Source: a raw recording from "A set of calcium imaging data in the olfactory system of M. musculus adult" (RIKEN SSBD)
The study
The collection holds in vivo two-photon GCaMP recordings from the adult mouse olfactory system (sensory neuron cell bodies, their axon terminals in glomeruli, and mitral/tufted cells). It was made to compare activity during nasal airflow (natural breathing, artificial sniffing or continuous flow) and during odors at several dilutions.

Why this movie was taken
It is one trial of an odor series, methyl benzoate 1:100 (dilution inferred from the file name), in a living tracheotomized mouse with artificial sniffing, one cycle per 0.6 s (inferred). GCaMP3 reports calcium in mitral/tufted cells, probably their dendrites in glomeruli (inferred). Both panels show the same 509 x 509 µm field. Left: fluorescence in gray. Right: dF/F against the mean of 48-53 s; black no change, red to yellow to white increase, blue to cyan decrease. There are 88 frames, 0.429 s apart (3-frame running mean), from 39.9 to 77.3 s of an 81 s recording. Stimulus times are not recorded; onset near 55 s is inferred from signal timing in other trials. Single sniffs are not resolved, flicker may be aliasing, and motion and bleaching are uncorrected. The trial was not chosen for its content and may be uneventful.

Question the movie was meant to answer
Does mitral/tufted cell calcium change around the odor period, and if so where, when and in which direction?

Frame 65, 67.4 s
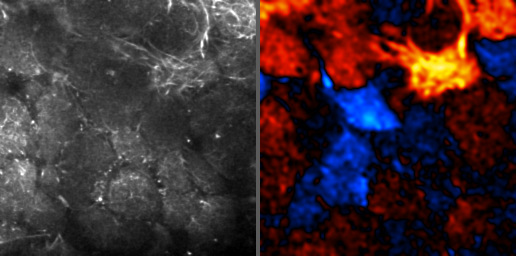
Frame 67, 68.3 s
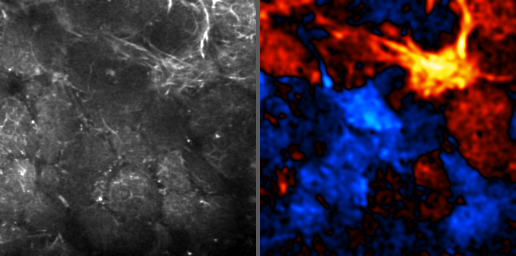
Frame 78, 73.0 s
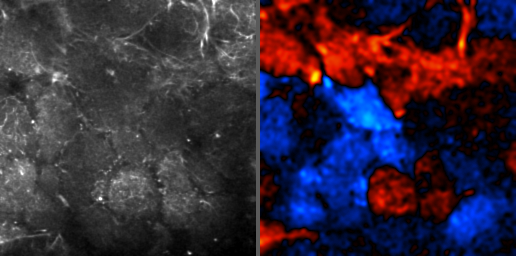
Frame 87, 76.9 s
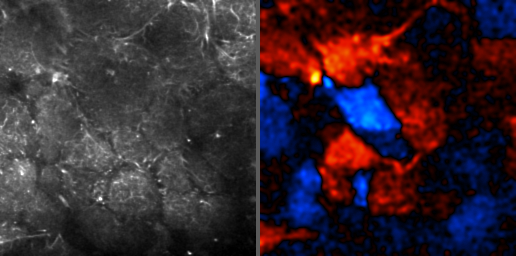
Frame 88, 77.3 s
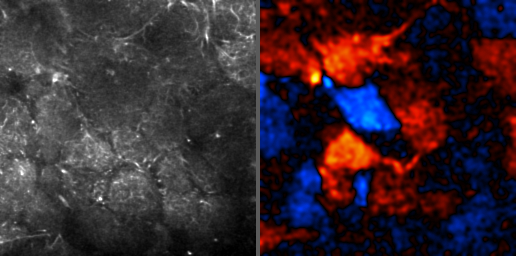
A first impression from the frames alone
One glomerulus reactivates and overshoots 7-10 s after the probable odor end. The frames show this territory excited at onset, suppressed for about 15 s, then climbing from 74 s to about 45% above reference at 77.3 s with sharp borders and still rising. The upper neighbour stays about 30% low. The notes report recovery within about a second of the same time in two repeats. That delay is long for simple GCaMP3 or synaptic kinetics. Possible causes are rebound after inhibition, receptor recovery with residual odor, or an unrecorded airflow event (inference).

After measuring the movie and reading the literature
Two silenced smell units switch on after odor
In one mouse's smell center, two neighboring units that had been quieted by a strong odor stayed quiet for about five to seven seconds after it apparently ended, then became brighter than before the odor in all three trials; the cause is not known.

No odor-free trial, lower dilution or valve log was available, so the cause of this event is untested. What is seen is solid within its limits: two of two neighboring territories overshoot in three of three trials, in one field of one mouse.

In this trial the upper territory was strongly excited for about two seconds at odor onset, fell below its pre-odor level at 58 s, stayed there for some 17 s, and climbed to about +60% at 77.3 s in the linearised gray panel. The color panel agrees with the reader's lower figure of about 45%. A second territory just below followed with +29%. Profiles across the boundary and different trial-to-trial sizes show that the reader's single glomerulus is two, although two lobes are not strictly excluded. The final rises are four to ten times the largest equally long rise before odor. The upper neighbor stays low, as the reader said.

Drift is below half a pixel, no frames repeat, and the typical tile hardly changes over these seconds. The three-frame averaging blurs times by about 0.4 s and cannot make the rise. The excerpt stops while the signal is still climbing.

A sharp transition at 67.2-68.1 s marks the apparent odor end. The two territories leave their trough 5-7 s later and pass their starting level at 73.9-75.6 s. The delay from the valve itself is inferred.

A common airflow event is unlikely, since changes near 74 s barely exceed pre-odor ones and glomeruli restart at staggered times. I lean to slow washout of a strong odor, which re-drives glomeruli held down at high concentration (about 45%). Published glomeruli often rise and then fall with concentration. A slow circuit rebound is almost as likely (about 40%). Against rebound, only 15 of 54 deeply suppressed tiles overshoot here, and the deepest end lowest. For it, deeper tiles rise more in two of three trials. Against washout, the lower territory shows little convincing odor drive at onset, and which territory leads is not fixed: clearly the lower in trial 1, narrowly the upper here, ambiguous in trial 2.

Activity after odor end in previously suppressed mouse glomeruli is known, most closely in PMC13066794 and earlier in PMC3578271. What may be new is only the long silent delay, which I did not find in the passages read. The source paper could not be found; its figure S4A-S4B may plot these traces.

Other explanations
1. Circuit rebound or slow release from inhibition or adaptation, the inverted OFF state of PMC13066794 (about 40%). For: both territories were suppressed during odor; among suppressed tiles deeper ones rise more in trials 1 and 2 (r -0.43, -0.24), though not in the main trial (-0.01). Against a simple form: only 15 of 54, 18 of 61 and 16 of 57 deeply suppressed tiles end above +10%; N does not rebound; U was most suppressed in trial 1 (-36%) yet overshot least (+41%); deeper troughs go with lower end levels over all tiles (r +0.29 to +0.35); restart takes 5-7 s. Release from glomeruli that fire at odor end could add the delay; not tested.
2. Unlogged airflow, valve or sniff event near 74 s (about 8%). Against: largest frame-to-frame change at 72-77 s is 0.026-0.028, near the pre-odor maximum 0.024-0.025 (the last frame, 0.028-0.033, is slightly higher) against 0.19-0.30 at onset; staggered starts; changing leader. An event at the same time in every trial is not excluded.
3. Spontaneous activity or slow oscillation (about 3%). Against: same territories and timing in three trials; pre-odor SD 1.4-3.4%.
4. Motion, focus, bleaching or display artefact (about 2%). Against: checks.
5. Other (about 2%).

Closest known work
Nearest: PMC13066794 (opened): mouse mitral/tufted glomerular calcium during and after 5 s odors. Same: distinct OFF ensembles, suppressed-then-activated glomeruli, persistence for seconds; it names rebound excitation after suppression. Differs: awake, GCaMP6f, other odors, no artificial sniffing. Left as new at most: a 5-7 s silent delay before overshoot, and a leader that changes between trials; I did not find these in the passages read, which were not the whole paper.
PMC3578271 (opened): juxtaglomerular neurons and glomerular regions with OFF and inhibited responses; rebound firing above baseline in 4 of 7 inhibited cells, variable between trials; 2% of 91 responding glomerular regions OFF. Differs: rapid resumption, different cells.
PMC11908152 (opened): nearly half of mitral/tufted glomeruli rise then fall with concentration. Supports washout; no post-odor delay in the passages read.
PMC5719977 (opened): no match to the offset terms.
PMC4585128 (abstract opening only): habituation of glomerular responses after 30 s odor.

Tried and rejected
Rejected: the single-territory reading; drift, repeated frames, saturation; whole-field gain or focus change.
Came out mixed: suppression depth as predictor. Deeper tiles end lower, yet rise as much or more, so depth does not rule out rebound.
Narrowed: a reliable leader change; only trial 1 is clear.
Inconclusive: onset and late maps in U match (r 0.77-0.81), but baseline-minus-suppressed maps match as well or better (0.86-0.94).
Not testable here: 77.3-81 s, other dilutions, airflow-only trials, valve log.

